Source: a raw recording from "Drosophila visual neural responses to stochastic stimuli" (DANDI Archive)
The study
The authors image neurons of the motion-detection circuit in the optic lobe of living fruit flies by two-photon microscopy during visual stimulation. They alter ion channel expression in single cell types to ask how the timing of excitatory and inhibitory inputs relates to the speed tuning of motion detection.

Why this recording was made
It is one of many, from control and manipulated flies, and was not chosen for what it shows. This female fly carries RNAi against the calcium channel cacophony in the inhibitory amacrine cell CT1. The single grey panel shows CT1 terminals in the lobula with GCaMP6f (brighter when calcium rises; 930 nm excitation). The clip covers 0 to 59.69 s in 195 frames, about 0.31 s apart, each averaging 4 raw frames (2535-3314 of 11577), so faster changes are blurred. Times assume 13 Hz; the series header says 3 Hz, taken to be an error. The stimulus during the clip is not stored. Stripes or uniform flicker are probably stray stimulus light; black margins and jumps can come from earlier motion correction. Smoothed by 1 px, fixed contrast, enlarged 2x; no bleaching correction; scale and orientation unknown.

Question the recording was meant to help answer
How does calcium in CT1 lobula terminals behave over time during visual stimulation when cacophony is targeted by RNAi?

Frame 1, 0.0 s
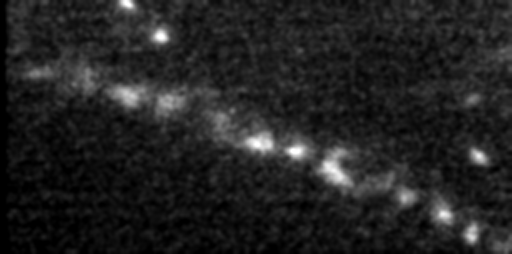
CT1 is a single giant amacrine cell per optic lobe, thought to be GABAergic, that places a terminal in each visual column of the medulla and the lobula. Other work suggests that the thin neurites joining these terminals isolate them electrically, so each acts as a nearly independent local unit. In the lobula, the terminals respond to light decrements, driven largely by Tm9, and are thought to inhibit the dendrites of T5, the OFF motion detector. Depolarisation normally opens voltage-gated channels, including the Cav2-type channel cacophony, and the calcium that enters triggers transmitter release. RNAi should weaken this step, but how much channel remains here is unknown. GCaMP6f reports the net calcium, including entry through other channels and clearance.

The terminals now form a beaded chain, as expected for columnar endings along one lobula layer, with fainter stretches between the swellings and a few compact spots away from the chain. All the swellings carry measurable GCaMP signal, strongest in the mid-chain terminals, where one is a compact spot and its neighbour a branched one. That unevenness could reflect resting calcium, ongoing visual drive, sensor level or focus. One frame cannot separate these, so it serves as a reference, not a proven resting state.

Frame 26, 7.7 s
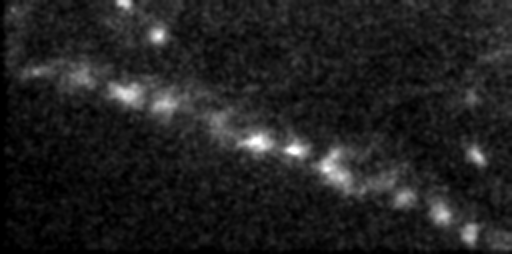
Calcium in the CT1 terminals wavers by about 10 to 15% over these 8 s, with little net change along most of the chain. The endings from the broad mid-chain one to the far end weaken together between about 3.5 and 5.5 s and are slightly above their starting level from 6.5 to 7.4 s, while the separate spots hold steady. The branched terminal's dimmer look at 7.7 s lasts only that frame. The second ending of the broad pair nearer the other end rises by about a fifth over the same seconds, which could be calcium in one column or a slightly different depth. No rise spreads from ending to ending.

Faint background striping, present from the start, gives way at about 3.4 s to a background that changes unevenly between frames. If both are stray stimulus light, the display changed as the terminals weakened, and OFF drive may have eased. They recover without the striping, though, so the link is a guess.

The mid-chain terminals stay strongest, so lasting differences in sensor amount, terminal size, focus or resting calcium explain the unevenness better than a brief visual response. This does not show that the RNAi silenced the terminals: averaging could hide fast responses.

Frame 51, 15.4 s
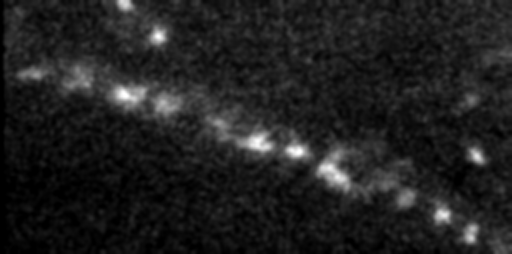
Calcium in the CT1 terminals probably falls together around 13.4 s, after several seconds at a higher level, in the part of the chain from the broad mid-chain ending to the far end. These endings average about 14% brighter from 9.7 to 13.3 s than from 13.4 to 15.4 s, most in the last far ending and the branched terminal and least in the compact ending. The separate spots and the broad pair hardly follow, so laser power is an unlikely cause. A low at 8.9 to 9.2 s lasts only two frames.

The faint background striping returns from about 8.6 to 13.2 s, so the higher level ends with it. If the striping is stray stimulus light, OFF drive to many columns may have eased then, letting calcium clear that had entered through channels left after RNAi or other routes. The same endings were already as bright just before the striping began, and the chain shifts at 10.2 s, so a depth change remains possible.

By 15.4 s the same endings are strong and faint as at 7.7 s. The branched terminal's recovery after 8.9 s argues against steady bleaching as the cause of its dips.

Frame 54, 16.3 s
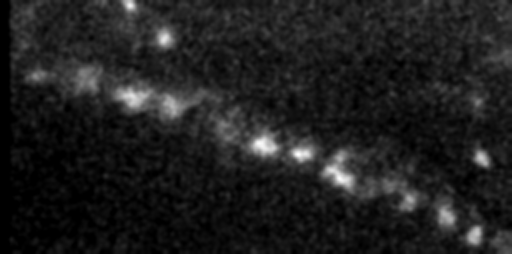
The CT1 terminals show no clear calcium event in this second. The whole chain and the separate spots step sideways together by about the same amount, and the dark margin widens with them, so this is the motion correction or the brain shifting, not terminals changing shape or moving relative to each other.

Small differences remain after allowing for the shift. The broad mid-chain terminal loses its faint tail and becomes more compact, the thin stretch beside it turns diffuse, and the branched terminal's side branch stands out more while its trunk keeps its signal. Of the two far endings, the larger dims slightly while the last one does not. These changes are mixed in direction and coincide with the movement, so a slightly different depth of each arbor is probably being sampled. A calcium wave or shared visual response should brighten neighbours in sequence or together, which does not happen here. The branched terminal's wavering may therefore be partly focus.

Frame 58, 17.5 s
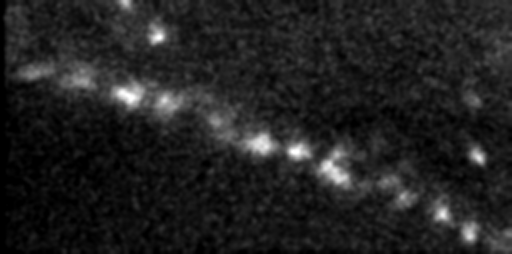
The CT1 terminals again show no calcium event that outlasts the flicker between frames. The whole chain and the separate endings drift partly back together as the dark margin narrows, reversing the earlier step, and the broad mid-chain terminal regains some of its faint tail. That return fits the idea that its tail was lost to a focus change rather than a fall in calcium.

Toward the other end of the chain, one swelling looks more concentrated by 17.5 s, its neighbour loses a slanting extension after 16.3 s, and a small spot stands out in the faint stretch beyond. A brief local calcium rise in one column is possible, since CT1 terminals can act independently. But the sharpening appears mainly in the last frame, along with outline changes in nearby endings, so sampling a slightly different depth is more likely. The branched terminal keeps its form and roughly its brightness.

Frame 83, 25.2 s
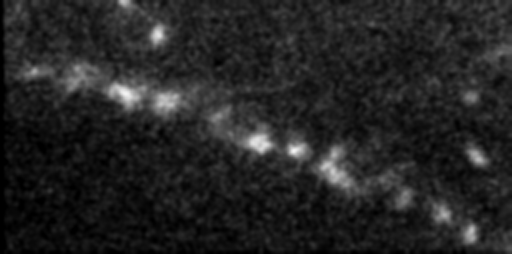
The CT1 terminals show the largest shared change so far, in the part of the chain from the broad mid-chain ending to the far end. These endings fade from about 21 s to roughly two thirds of their earlier level at 22.5 s, recover within about 0.6 s and overshoot slightly near 23.4 s. The branched and far endings fall most. The first of the broad pair nearer the other end barely changes, and the second rises by about a fifth by 24 s. The separate spots stay level, so a drop in laser power is unlikely, and the compact ending does not spread out as it dims, so blur is not the whole cause. GCaMP6f can follow a recovery this fast, so calcium may have cleared and then re-entered many otherwise independent terminals, through channels left after RNAi or other routes. A tilt in depth that affects one end more could do the same.

The background striping runs again from about 18.5 to 23.7 s. The dip falls near its end but does not start or stop with it, so a stimulus cause is unproven.

By 25.2 s the branched, compact and far terminals have dimmed again, but the second of the pair is brighter than at 17.5 s. A thin, faint process, probably a neurite, now shows beside the chain, so this uneven change is probably partly focus.

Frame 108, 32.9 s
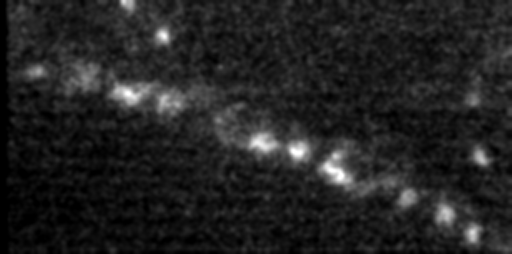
Calcium in the CT1 terminals probably rises together from the compact ending to the far end. These endings are dim at 26.5 to 27.7 s, brighten from about 28.3 s and are highest from 31 to 32.7 s. By then the larger far ending is about 50% brighter, the last one about a third, and the compact and branched terminals about a quarter. The broad ending rises less. The broad pair nearer the other end does not rise and its second member fades, while the separate spots gain only a few per cent, so laser power is an unlikely cause.

Faint background striping is present from about 28.6 s, ten seconds after it last appeared and five after it stopped. This regular alternation fits a display schedule better than chance stray light. OFF input to some columns could have depolarised their terminals as the display changed, with calcium entering through residual cacophony or other channels. A rise limited to part of the chain would fit CT1's local independence.

However, the process seen beside the chain at 25.2 s is lost as outlines change. A tilt in depth, or brain movement timed to the stimulus, could therefore explain part of the rise.

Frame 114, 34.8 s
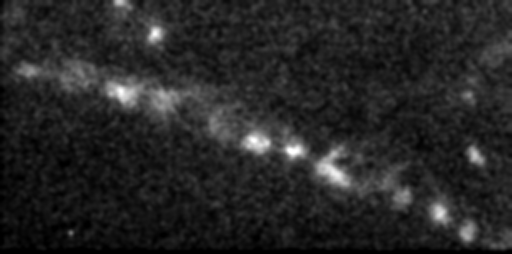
The CT1 mid-chain terminals dip and largely recover within 2 s, which is probably not a simple fall in calcium. The branched terminal and its two neighbours fade through 33.8 s, are weakest around 34.2 s and brighten again by 34.8 s; the compact neighbour dips least. The separate spots also lose a tenth or more around 33.8 to 34.5 s. Outlines blur during the dip, and the branched terminal's side branch is crisp again as the whole chain shifts at 34.8 s, so movement within each averaged frame, or a small depth change, fits best.

The branched terminal's trunk stays somewhat dimmer than at 32.9 s. The last far ending drops at 33.5 s and stays roughly a fifth below its recent level, so its earlier rise does reverse, while the larger far ending only wavers. The background striping ends around the same time, after about five seconds. If it was stimulus light, depolarising drive may have eased, letting calcium clear from some terminals. The softened spots mean focus could account for part of this fall, so a stimulus-linked one remains a guess.

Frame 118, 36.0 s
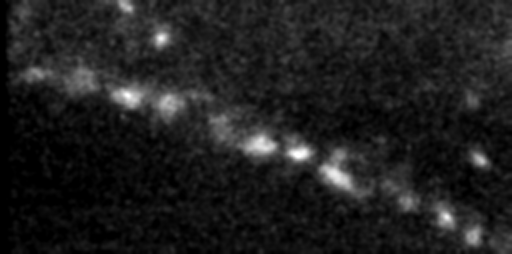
The CT1 terminals show no sustained calcium change over this second, and the mid-chain endings complete their recovery from the dip at 34.2 s. The branched terminal's trunk is bright again by 35.4 to 36.0 s, and its compact neighbour and the ending beyond that stay strong. The far endings soften at 35.1 s and partly return, which is within their usual flicker.

The branched terminal's side branch shrinks from a clear prong to a small lump from 35.1 s onward, while the trunk keeps its signal. Calcium could fall in one branch alone, but the faint strand beyond it also changes course from frame to frame, and the whole chain, with the separate spots, shifts at 36.0 s. Sampling a slightly different depth of the arbor is therefore more likely.

The background becomes uneven, darker on one side of the chain at 35.1 and 36.0 s. If this is stray stimulus light, the display was probably changing, yet no shared response stands out at this time resolution. That alone cannot show that the RNAi worked.

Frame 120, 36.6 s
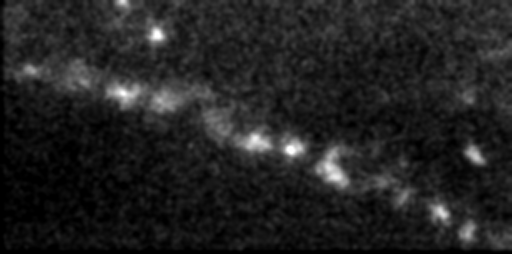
The CT1 terminals show no clear calcium event in this 0.6 s. The chain and the separate spots shift together by 36.6 s, so the tissue or its registration moved, not single endings.

The branched terminal's side branch, a small lump at 36.0 s, is diffuse at 36.3 s and a clear prong joined to the trunk again at 36.6 s, while the trunk loses some brightness. GCaMP6f could report a rise in one branch this fast, but the opposite change in the trunk and the simultaneous shift point to a slightly different depth of the arbor. The quick return also weakens the idea that calcium had fallen in that branch alone.

The broad ending on the near side of the compact one dims somewhat, and the second member of the broad pair turns diffuse, while the compact ending keeps a bright core. A small calcium fall in some columns is possible, but the softened outlines again favour focus, so these frames say little about what the RNAi did.

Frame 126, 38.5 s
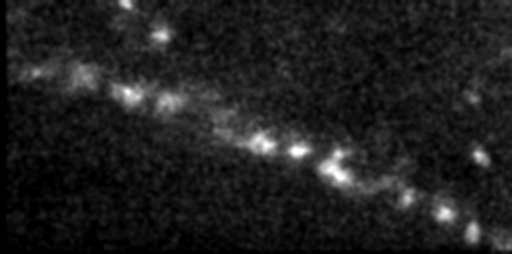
The CT1 terminals keep a roughly steady average calcium level, apart from a small dip and recovery in part of the chain. The branched terminal and the two far endings are weaker around 37.5 s and brighter again by 38.5 s, while the compact ending next to the branched one stays bright at 37.5 s. Independent columns could do this, with calcium entering some terminals as it clears from others, but the change is little larger than the usual flicker. The broad ending beside the compact one is strong again from 36.9 s, so its earlier dimming was not a sustained calcium fall.

The faint strand beyond the branched terminal forms a nearly continuous curve toward the far endings at 36.9, 37.5 and 38.5 s, but is patchier between. It is probably a thin neurite of the kind thought to isolate CT1 terminals. Its coming and going suggests that it moves in and out of focus; no calcium signal visibly travels along it.

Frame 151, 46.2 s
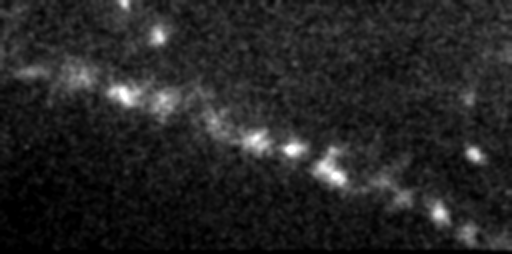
The CT1 terminals probably go through a shared rise and fall in GCaMP signal along much of the chain. From about 38.5 to 42.3 s the endings from the broad mid-chain one to the far end run some 14% above the level of the two seconds before. They ease slightly, then drop together near 44 s and stay low until about 45.5 s, except the larger far ending, which stays bright. The separate spots change little. The mid-chain endings are bright again by 46.2 s, while the last far ending, low from 44 s, is diffuse.

The background striping is clear from about 38.8 to 43.4 s, ten seconds after its previous run began, so the higher level again roughly coincides with it. If the striping is stimulus light, changing OFF drive could have raised average calcium in these columns through channels left after RNAi, or other routes, and let it clear afterwards. In CT1 lobula terminals without this knockdown, calcium rises to dark bars and falls to bright ones at the same place (PMC8371135), so the average during flicker depends on which outweighs the other.

However, the branched terminal's side branch lengthens and bends as its trunk dims, and the chain drifts. A depth change, perhaps itself timed to the stimulus, could explain much of this.

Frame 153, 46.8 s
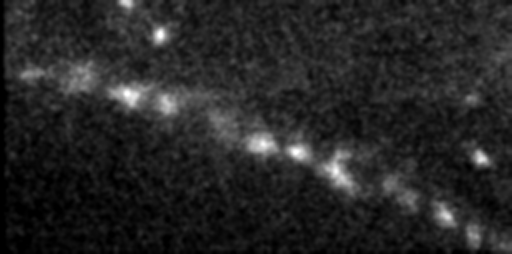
The branched CT1 terminal loses the bright spot at the outer end of its trunk within one frame, by 46.5 s, so its recovery at 46.2 s was brief. By 46.8 s its strongest signal sits where the side branch joins the trunk. GCaMP6f can report a partial calcium fall this quickly, and the dimming comes before the chain and separate spots shift together at 46.8 s, so sideways movement alone does not explain it. However, the peak moves within a single terminal, and the strand beyond it bridges the gap at 46.5 s and is lost by 46.8 s, so a change in sampled depth remains more likely.

The compact neighbour dims slightly but keeps its core. The last far ending, diffuse at 46.2 s, is compact and brighter at 46.5 s, then softens again, which weakens the idea that its calcium had fallen steadily. The terminals show no shared rise or fall that would reveal a response or its loss through RNAi.

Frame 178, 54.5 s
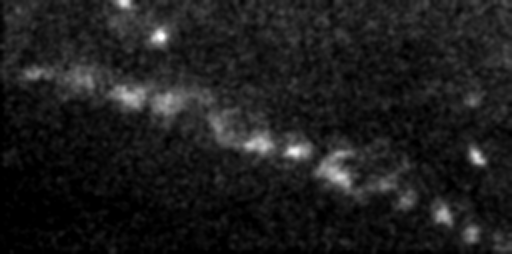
The CT1 terminals hold a fairly steady average GCaMP signal until about 53.3 s, brighten briefly at 53.5 to 53.8 s, and dip at 54.2 to 54.5 s in the mid-chain and far endings. The fall at the end is therefore brief and starts from a short peak; it is not a slow loss along the chain. The first of the broad pair is an exception and weakens gradually, mainly from about 51.7 s. The nearest separate spots stay bright at 54.5 s, arguing against lower laser power or bleaching.

The background striping runs again from about 48.9 to 53.8 s, yet no clear shared rise accompanies most of it. This weakens the earlier hint that calcium is higher whenever the striping is present, unless the response varies or the sampled depth has changed.

Depth clearly matters here. The branched terminal's side branch is a short prong until about 50.5 s, then lengthens into a curved hook continuous with the trunk by 53.2 s, and the faint stretch next to the broad mid-chain ending sharpens into a thin process by 54.5 s. Adult terminals are unlikely to grow this fast, so neurites coming into focus fits better. Calcium clearing as the display changed near 54 s is also possible, and nothing here isolates an RNAi effect.

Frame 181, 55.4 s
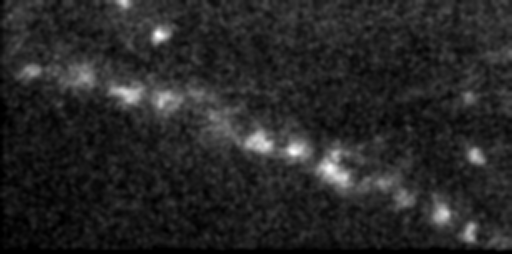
The CT1 mid-chain terminals regain GCaMP signal within about 0.6 s, so their dimming at 54.5 s was brief. The branched terminal's trunk brightens from 54.8 s, the broad ending beside the compact one follows by 55.1 s, and both endings at the far end also strengthen. The compact ending peaks at 54.8 to 55.1 s and then eases, while the nearest separate spot softens slightly by 55.4 s. Calcium entering several columns through residual cacophony or other channels could produce this rise. The background striping is absent and the background changes unevenly between frames, which might reflect stimulus light, but no single change in it matches the recovery.

The branched terminal's hook shrinks to a short prong by 55.1 s as its trunk brightens, and the thin process beside the broad ending turns diffuse by 55.4 s. The whole chain also steps sideways at 54.8 s, just as the brightening begins, and returns by 55.4 s. Movement to an earlier depth is therefore at least as likely as a calcium rise, and the arbor's drift through focus can reverse quickly.

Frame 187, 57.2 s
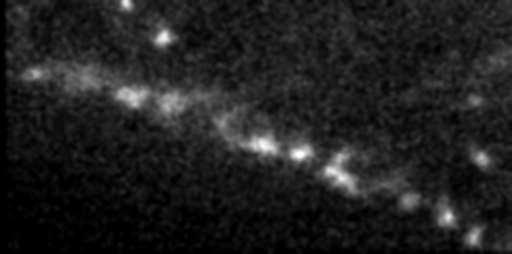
The CT1 terminals go through another brief dip and recovery, leaving no clear net calcium change. The branched, compact and broad mid-chain endings weaken around 56.0 s, and the last far ending is softest at 56.3 s. Most are bright again by 56.6 to 56.9 s. Calcium clearing and re-entering across several columns could do this, but the separate spots on both sides of the chain also soften at 56.3 s, so movement or a small depth change fits better.

The branched terminal's side branch is nearly detached from its trunk at 56.0 s, rejoins it by 56.3 s and is a longer prong by 57.2 s, when the thin process beside the broad ending sharpens again. These two features also appeared together at 54.5 s, which fits the arbor returning to a similar depth.

The background is darker on one side of the chain at 55.7 to 56.0 s and again at 57.2 s, and recovers between. If this flicker is stray stimulus light, the display was probably changing, yet no sustained shared response follows; averaging could hide a fast one, so the effect of RNAi remains unresolved.

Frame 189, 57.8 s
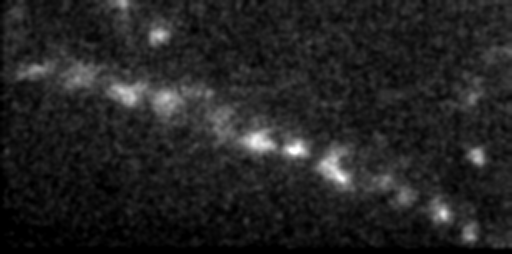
The CT1 terminals show no clear calcium event in this 0.6 s; the arbor appears to be leaving the depth it reached at 57.2 s. The thin process beside the broad mid-chain ending turns diffuse by 57.5 s, just as the branched terminal's side branch fades and nearly separates from its trunk, and the chain and separate spots step sideways together in the same frame. That joint loss with movement supports the earlier link between these two features and focus. The side branch rejoins as a broader, fainter lump by 57.8 s, and the trunk's strongest signal moves to its outer end.

The last far ending dims over both steps. Local calcium clearance could do this, but the separate spot nearest the opposite end of the chain softens too, so movement remains likely.

The background evens out by 57.8 s. If stray stimulus light causes this, the display may have changed again, but the compact ending's small dip and recovery is within its usual flicker, and no shared response accompanies it.

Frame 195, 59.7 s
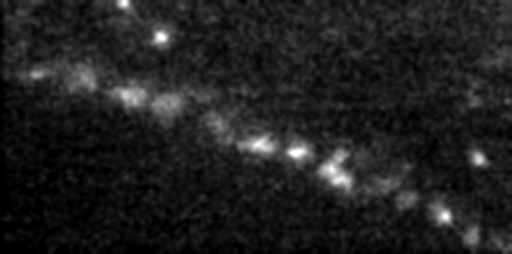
The CT1 terminals end the clip without a lasting calcium change shared by the chain. The compact ending is brightest at 58.5 s, weaker near 58.8 to 59.1 s and strong again by 59.7 s, while its broad neighbour is weaker at 58.2 to 58.5 s and recovers only briefly at 58.8 s. This mismatch is what independent columns could produce, but it stays within the usual flicker. The last far ending recovers from its earlier dimming, then turns diffuse by 59.4 s as its neighbour stays bright.

At 58.2 s the branched terminal's hook and the thin process beside the broad ending appear together again, fitting a shared change in depth. The separate spots near the opposite end sharpen by 59.4 to 59.7 s, also fitting refocusing.

Faint striping returns from about 59.1 s, ten seconds after its last onset, as expected if the display alternates regularly. Too little of it is left to judge a response. Over the minute the same terminals stay strongest, so average calcium is probably near balance, although the last far ending and the small one before the far pair finish about a fifth dimmer and the spots about a tenth. Without the stimulus record or a matched control, the RNAi effect stays unresolved.

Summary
CT1 is an inhibitory amacrine cell with a terminal in each visual column. Other work shows that its lobula terminals, driven largely by Tm9, act as nearly independent units: calcium rises to light decrements and falls to increments, and the cell probably inhibits T5 (PMC7069908, PMC8371135). Depolarisation lets calcium in, partly through cacophony in normal terminals; GCaMP6f reports the balance of entry and clearance.

Here the mid-chain endings stayed strongest for 59.7 s. The part of the chain from the broad mid-chain ending to the far end rose and fell together by roughly 10 to 20%, while the broad pair nearer the other end and the separate spots hardly followed. The largest event was a dip to about two thirds at 22.5 s, with recovery by 23.1 s. The far endings rose by a third to a half from 27 to 32 s. Shorter dips came near 34.2, 44 to 45.5, 54.5 and 56.0 s. Outlines often changed, so depth shifts probably explain some of these. The last far ending finished about a fifth dimmer; the spots lost about a tenth. No calcium wave travelled along the chain.

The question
The movie answers this partly for calcium behaviour and not for the RNAi effect. The background alternates about every 10.2 s between faint striping (roughly 0 to 3.4, 8.6 to 13.2, 18.5 to 23.7, 28.6 to 33.8, 38.8 to 43.4 and 48.9 to 53.8 s, and again from 59.1 s) and uneven flicker. Control recordings show the same period, so it is probably a display schedule. After slow drift is allowed for, the varying part of the chain averaged about 6% higher during the striping, which chance alignment rarely produces; the spots and broad pair did not follow reliably. This suggests a small stimulus-linked calcium change, but it is not proven: the 22.5 s dip fell within striping, the run from 48.9 s brought little rise, and brain movement timed to the stimulus could imitate it. One control clip showed no reliable average difference with its striping. Another fly with the same RNAi showed two rises shared by nearly all terminals, reaching about 1.6 times its typical level. Knockdown therefore does not always abolish shared calcium signals, but the stimuli may differ, so response sizes cannot be compared. Averaging could hide fast responses.

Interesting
1. Terminals differ stably in brightness, most clearly the compact ending against the faint stretches. This could mean that columns hold different resting calcium, or only different sensor amount, size or depth. The pattern is clear and its cause is open. A calcium-independent marker co-expressed in CT1, with volume imaging, would separate these.

2. One part of the chain varies together while the broad pair and spots do not. Columns looking at different parts of the display could receive different drive, or that end of the arbor could tilt in depth. The branched terminal's side branch and trunk mostly rise and fall together, so separate regulation within one terminal is not supported, although depth clearly alters its outline (54.5 to 55.1 s). Aligning responses to the recorded stimulus, with a structural marker, would decide.

3. The separate spots changed less than the chain at 21.5 to 23.4 s. They may be CT1 processes with weaker drive, or not report calcium at all; my confidence is low. Tracing the arbor, imaging flies without GCaMP and presenting local OFF flashes would identify them and show whether they are a fair reference.

